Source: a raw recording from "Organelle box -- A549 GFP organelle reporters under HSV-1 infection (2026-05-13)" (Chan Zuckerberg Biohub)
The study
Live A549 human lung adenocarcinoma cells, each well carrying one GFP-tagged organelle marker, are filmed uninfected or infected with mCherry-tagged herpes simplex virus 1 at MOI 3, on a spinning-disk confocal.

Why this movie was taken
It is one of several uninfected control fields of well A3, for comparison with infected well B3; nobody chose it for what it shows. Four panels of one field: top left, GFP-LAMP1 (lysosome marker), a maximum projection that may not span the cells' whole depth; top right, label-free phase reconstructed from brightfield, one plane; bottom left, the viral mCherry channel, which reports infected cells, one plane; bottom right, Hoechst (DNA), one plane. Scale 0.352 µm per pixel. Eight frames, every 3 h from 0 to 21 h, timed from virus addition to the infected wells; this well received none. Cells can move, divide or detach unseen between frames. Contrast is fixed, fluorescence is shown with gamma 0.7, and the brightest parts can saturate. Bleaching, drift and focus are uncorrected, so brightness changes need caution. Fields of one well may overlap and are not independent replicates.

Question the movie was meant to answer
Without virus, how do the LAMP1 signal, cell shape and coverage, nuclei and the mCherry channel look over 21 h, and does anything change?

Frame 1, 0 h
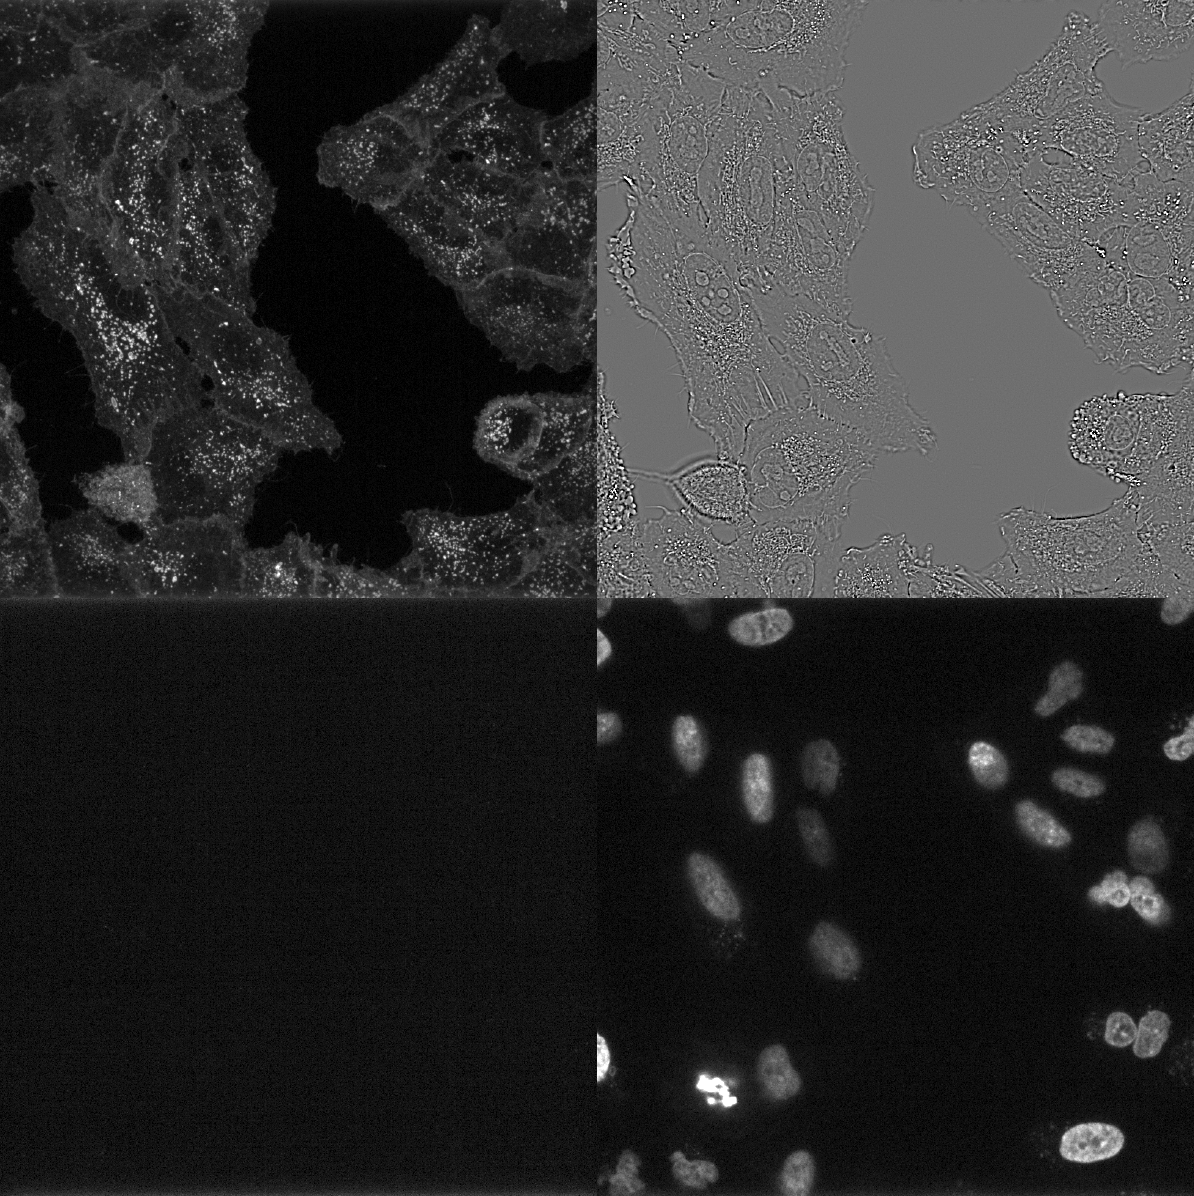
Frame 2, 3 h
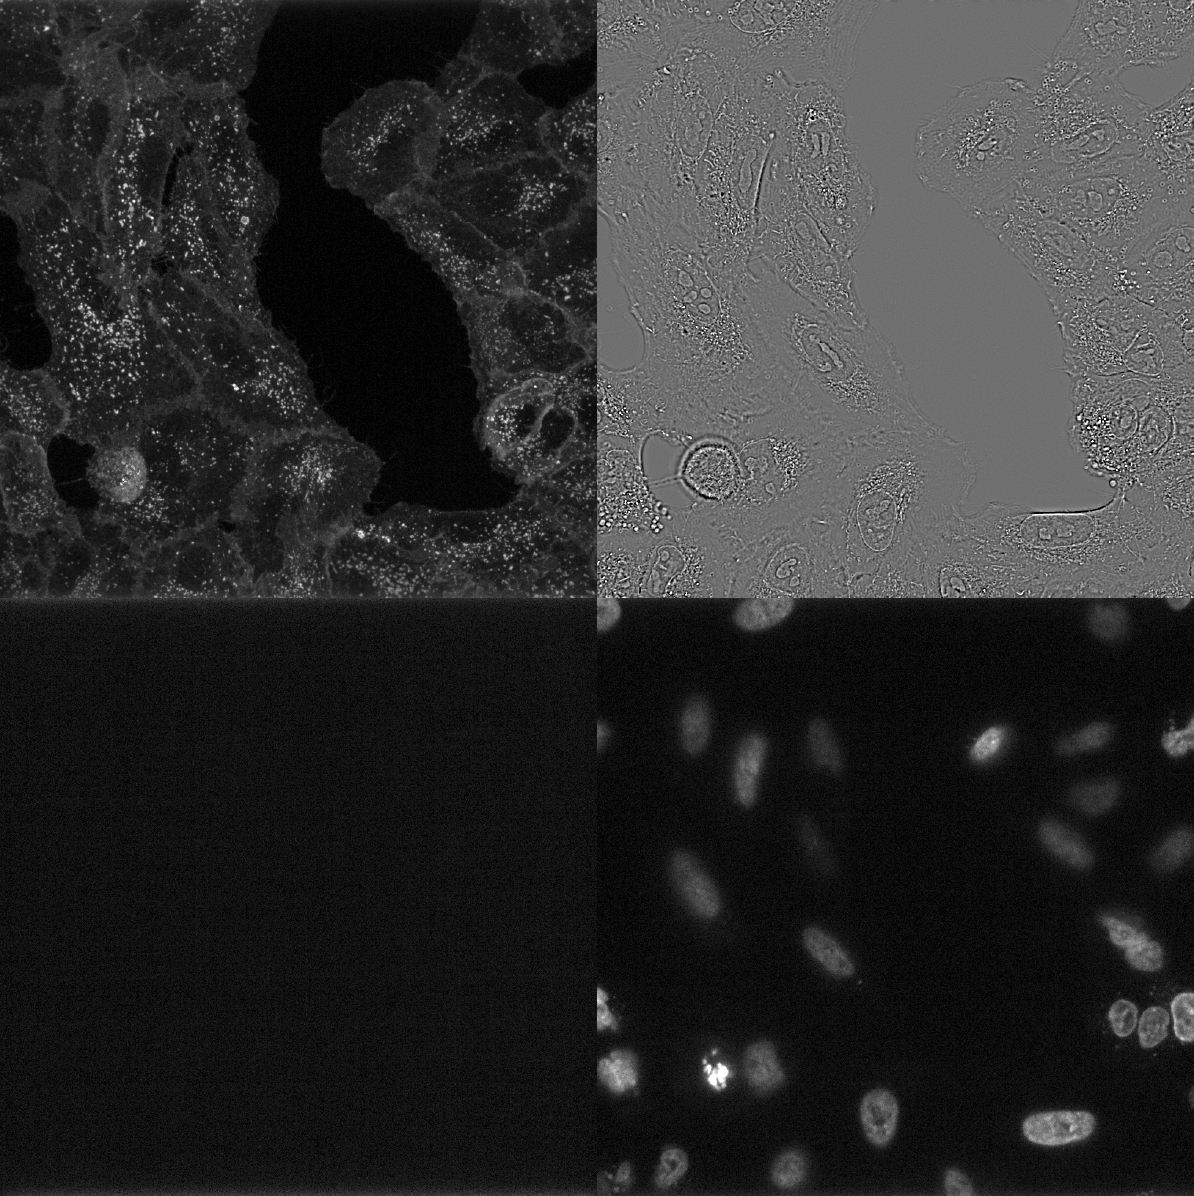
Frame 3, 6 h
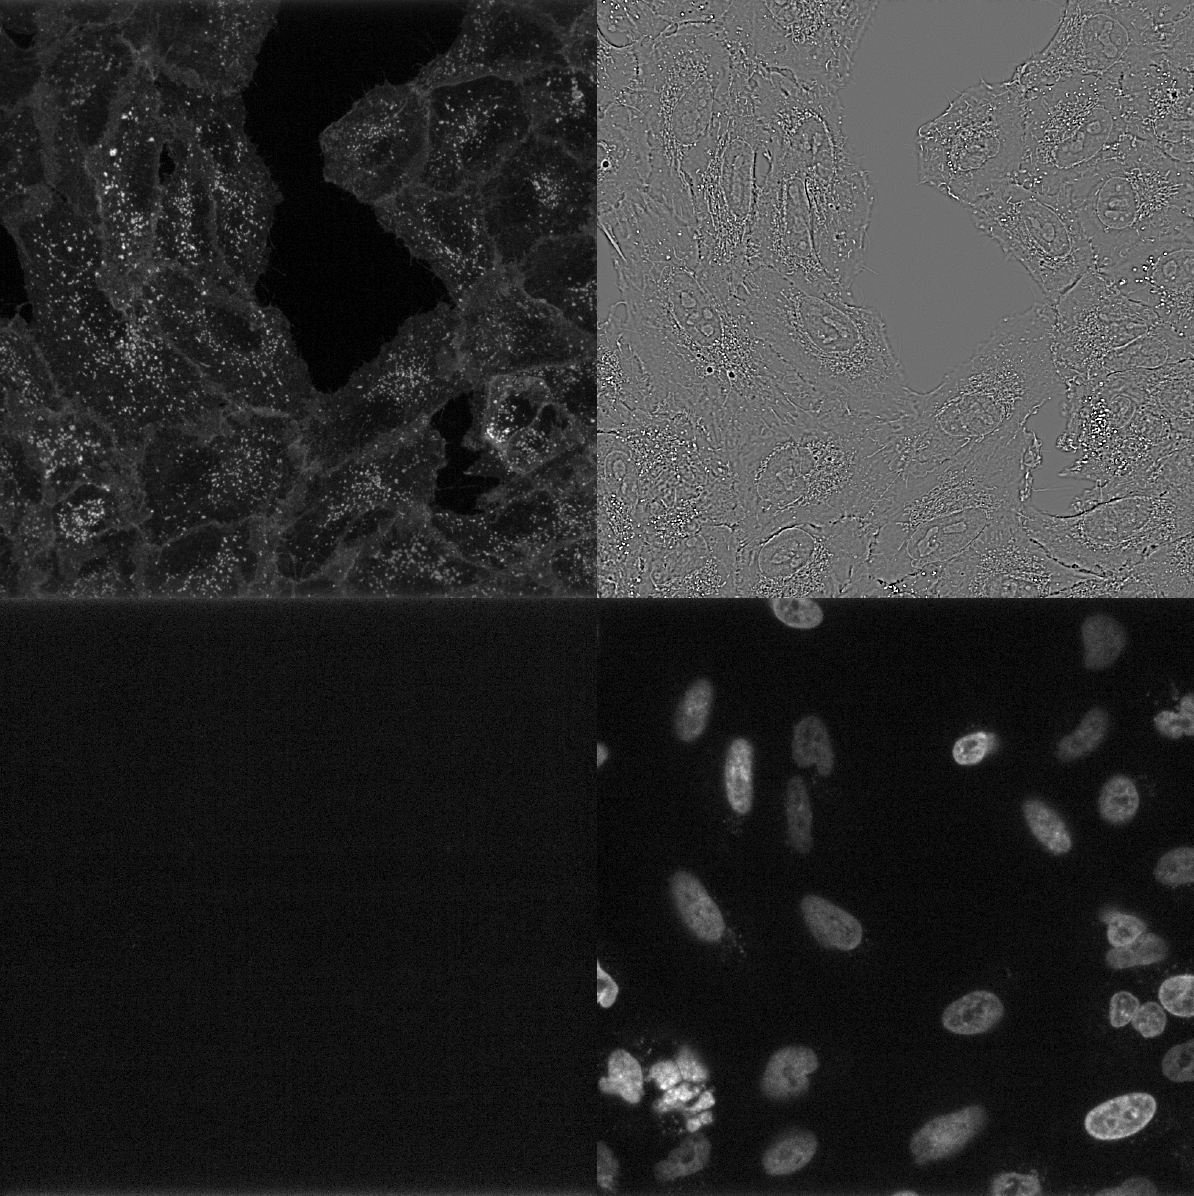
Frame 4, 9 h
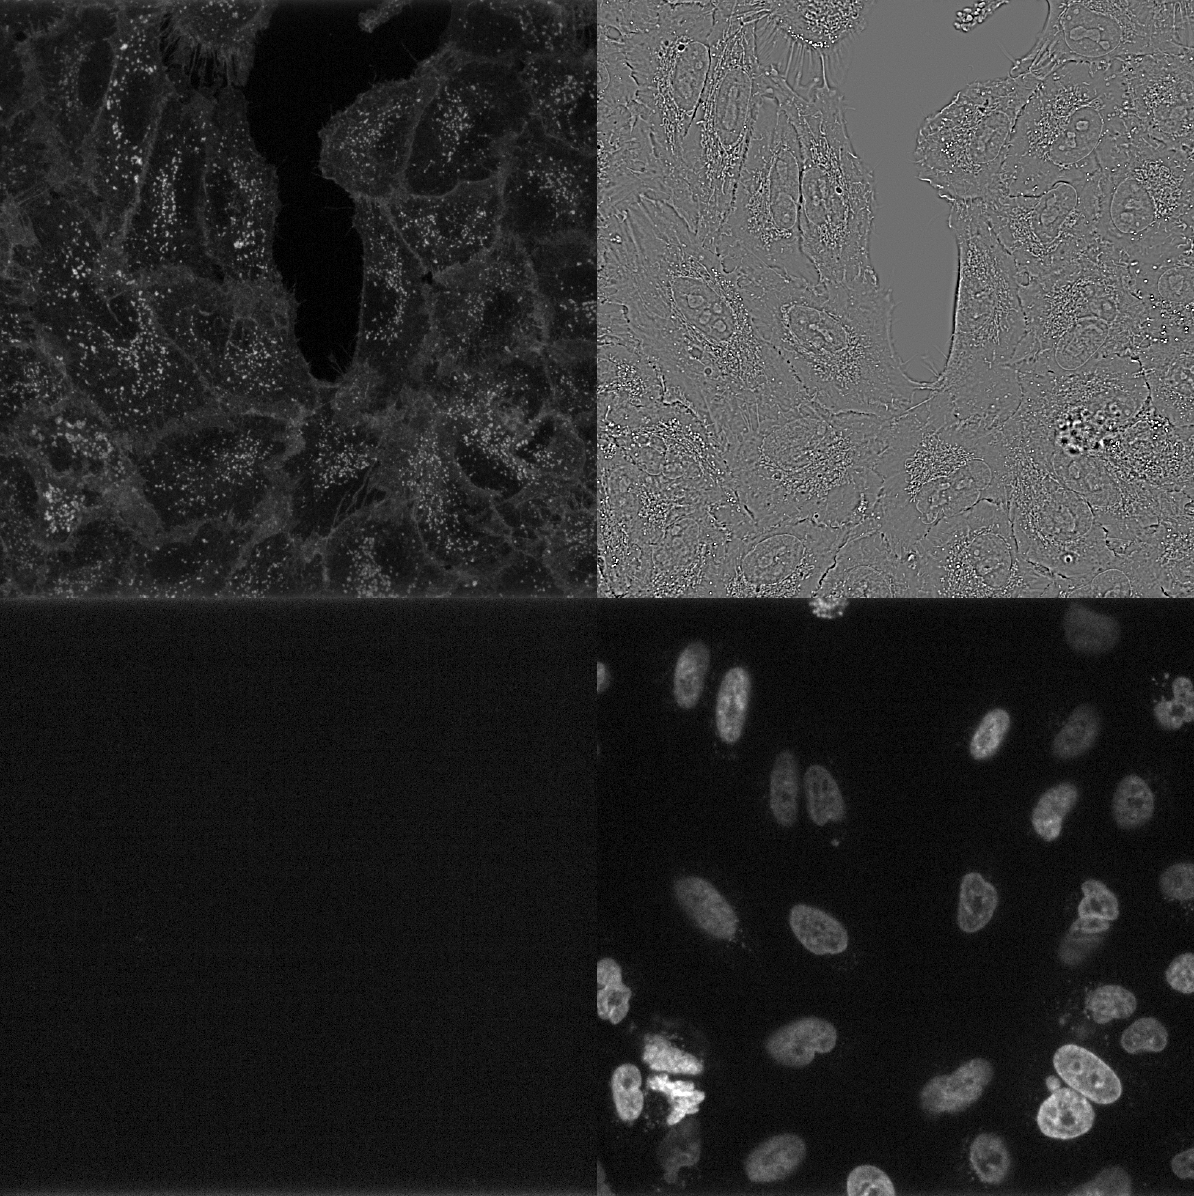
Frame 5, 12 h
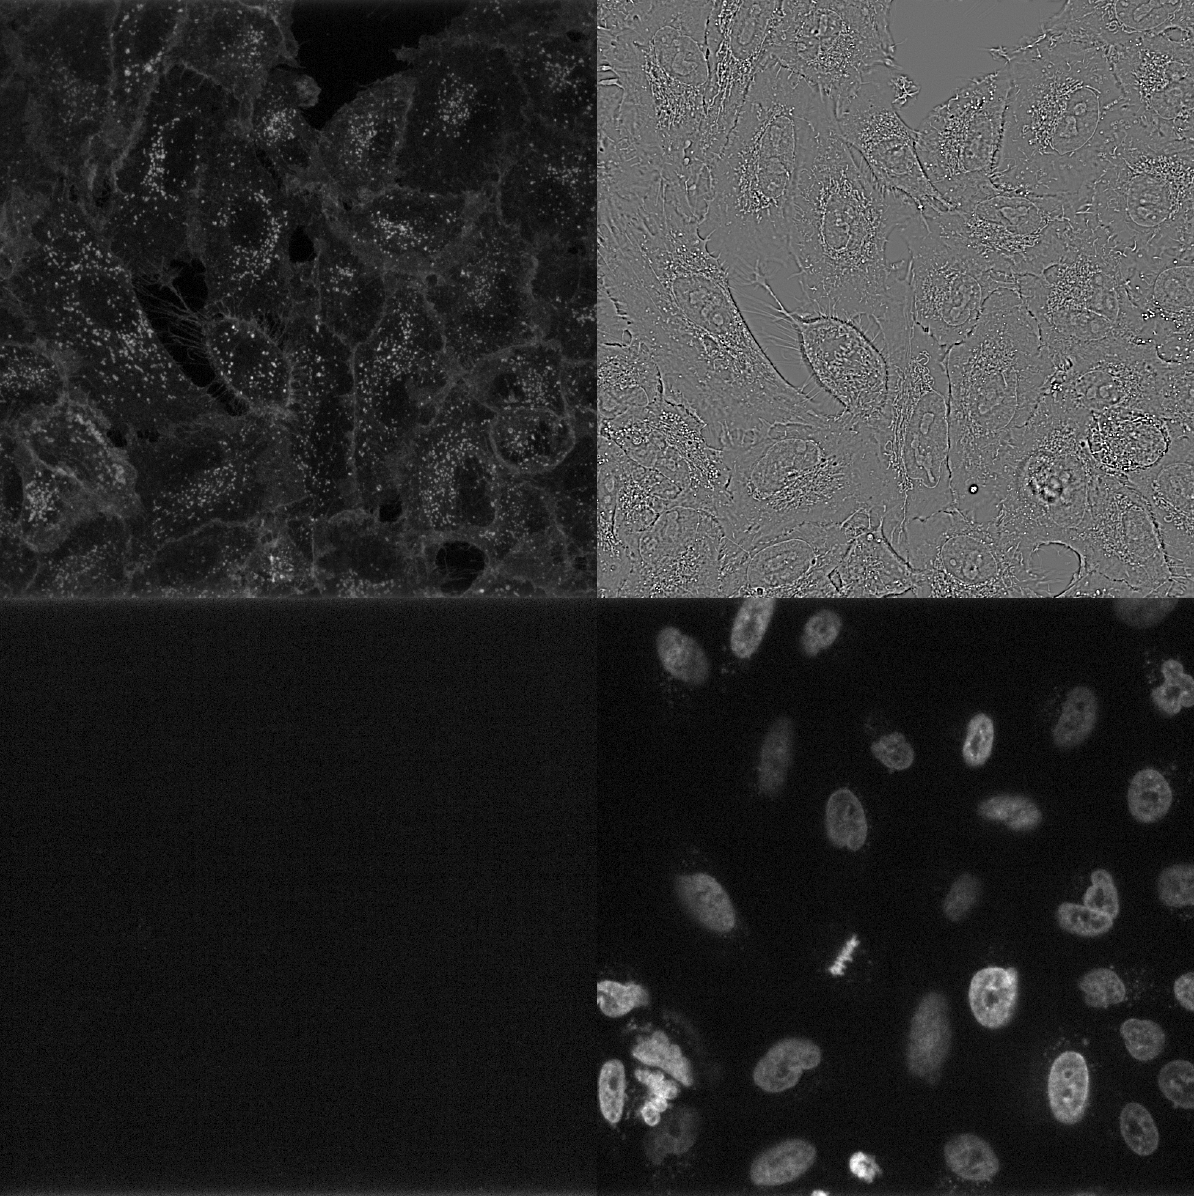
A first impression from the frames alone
A prolonged mitosis may end in two viable cells with unequal nuclear damage. A rounded cell has clumped, intensely Hoechst-bright DNA at 0 and 3 h. At 6 h flat cytoplasm with two groups of nuclear bodies lies in its place, divided by a LAMP1 border that is clear again from 12 h. One group is lobed and the other fragmented, and each has its own punctate lysosomes. Both persist to 21 h without shrinkage or blebbing. Condensation in two consecutive frames exceeds a normal mitosis, and mis-segregated chromosomes can form separate envelopes. Slippage would leave one cell, so the border favours aberrant cytokinesis. It is inferred that both cells came from the rounded one, since a neighbour may have moved in during the 3 h gap. Survival for 15 h with a shattered nucleus is the notable part.

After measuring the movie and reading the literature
Stalled division probably leaves two misshapen-nucleus cells
In an uninfected dish of human lung cancer cells, one cell stayed rounded with condensed DNA in two pictures three hours apart, and in the next picture two spread cells with lobed or multi-part nuclei lay in its place and remained for 15 hours; that they are its daughters is likely but was not seen.

What could not be tested comes first. No frame shows the division; DNA before and after cannot be compared because the early Hoechst signal saturates and is one plane; and no spindle, midbody, lamin or damage marker was imaged. The cause and mechanism are open, and this is one event.

A cell entering division rounds up, condenses its chromosomes and normally finishes within about an hour (established knowledge). In this uninfected A549 field one cell is round at both 0 and 3 h, with clumped bright DNA and a fine LAMP1 haze. It does not bleb, unlike dying cells in two other movies. By eye, five of five clear metaphase or anaphase figures at 12 h were gone one frame either side, though these are late, brief stages.

At 6 h the round cell is gone and two groups of nuclear bodies occupy its site. The lower group is less smooth in six of six frames, narrowly at 18 and 21 h; automated body counts fluctuate and do not show a lasting difference. A LAMP1 ridge lies along the gap, faint at 6 h, unclear by eye at 9 h, clear from 12 h. Both cells remain spread with lysosome puncta to 21 h.

Origin is inferred. Five of five adjacent nuclei at 3 h have a counterpart at 6 h, leaving the round cell as visible source. However, the matching treated the two groups as one object, so an arrival from the left edge or another plane is not excluded. Both groups are bright at 6 h, but differ at 9 h and were measured with a higher threshold than the field.

The first reading called the damage unequal. Shape is somewhat unequal; apparent DNA is split between 41:59 and 50:50, and no damage was measured.

Projection and sampling matter. LAMP1 is a maximum projection, so an overlapping cell edge could imitate a border; single-plane Hoechst can miss bodies, split one nucleus into apparent pieces or change totals; three-hour sampling hides arrivals. They could alter the border, counts and origin, but not produce the rounded condensed cell or its replacement in three channels.

A delayed, faulty mitosis ending in two cells is the best explanation (about 0.7). One multinucleate cell (0.13) and an arriving neighbour (0.12) remain. "Viable" means only attached and spread for 15 h; neither divided again.

The sequence was found in none of five other movies. The nearest opened paper shows prolonged mitosis and multinucleated A549 cells under Aurora A inhibition (PMC5356694); division after delay is a recognised fate (PMC12550545). What remains is one undrugged example, useful mainly as a caution when scoring control nuclei.

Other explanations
1. Slippage or failed cleavage giving one multinucleate cell, or overlap of a cell edge seen as a border: about 0.13. For: border faint at 6 h and unclear at 9 h. Against: clear border and separate outlines and lysosome clusters from 12 h.
2. One group came from a neighbour, the left edge or another plane: about 0.12. For: 3 h gap; one-plane Hoechst; assignment cannot separate the groups. Against: 5 of 5 adjacent nuclei accounted for; no extra LAMP1 cell body beside it at 3 h.
3. The rounded cell died or detached and others filled the site: about 0.04. Against: no blebbing, unlike dying cells in A_3_8 and B_3_11.
4. Drift, display or file artefact: about 0.01. Against: shift at most about 5 px; three channels agree.
Multipolar anaphase and bipolar anaphase with unaligned chromosomes cannot be separated.

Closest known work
Nearest opened: PMC5356694. In A549 and other lung cancer cells, Aurora A inhibition prolongs mitosis and gives micro- and multinucleated cells or death. Same: cell line, delay, abnormal nuclei. Differs: drug-driven, includes slippage.
PMC2289843 (opened): multipolar mitoses in WiT49, SW480 and HEK293 are prolonged and share DNA unevenly; daughter survival left largely open. Differs: spindle and DNA shown, no such nuclear follow-up in the passages read.
PMC12550545 (review, opened): prolonged mitosis may end in death, slippage, or division followed by G1. Covers this fate class.
PMC12738901 (opened; near-UV delays mitosis, CHO and HeLa), PMC10620154 (opened; light prolongs mitosis, RPE1), PMC10509460 (opened; SiR-Hoechst gives anaphase bridges without prolonging mitosis): possible cause only.
PMC7502055 (abstract only): most micronuclei persist after etoposide in HeLa, followed for up to 96 h. PMC9174277 (abstract only): CCAR2 loss, disturbed mitotic duration, multilobulated nuclei.
Left as new: only one undrugged, uninfected A549 example followed with a LAMP1 marker for 15 h.

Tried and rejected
- DNA conservation from 0-3 h to 6 h: not testable (saturation, one plane).
- Raised DNA content of the mother, proposed in my first version: withdrawn. Summed signal is about 4-6 times the field median where neighbours did not fuse into a segment, but that median includes dim, partial nuclei. Each group alone (458-675 at 12-21 h) is only about 0.9-1.4 times the upper-left neighbour (462-512).
- Steady "three or more bodies" in the lower group: not supported by automated counts.
- Automated segmentation fused the cluster with neighbours; hand-drawn lines were used instead.
- Phase registration failed (shifts up to 287 px); LAMP1 registration was used.
- Possible repeat in B_3_6 at 6-12 h: rejected, blebbed bright cell and lobed nuclei already beside it at 9 h.
- Bright nucleus in A_3_2 at 3-6 h: flat cell, later an ordinary nucleus.
- Bright lobed DNA in A_3_6 at 0 h: spread cell at the edge, origin unseen.

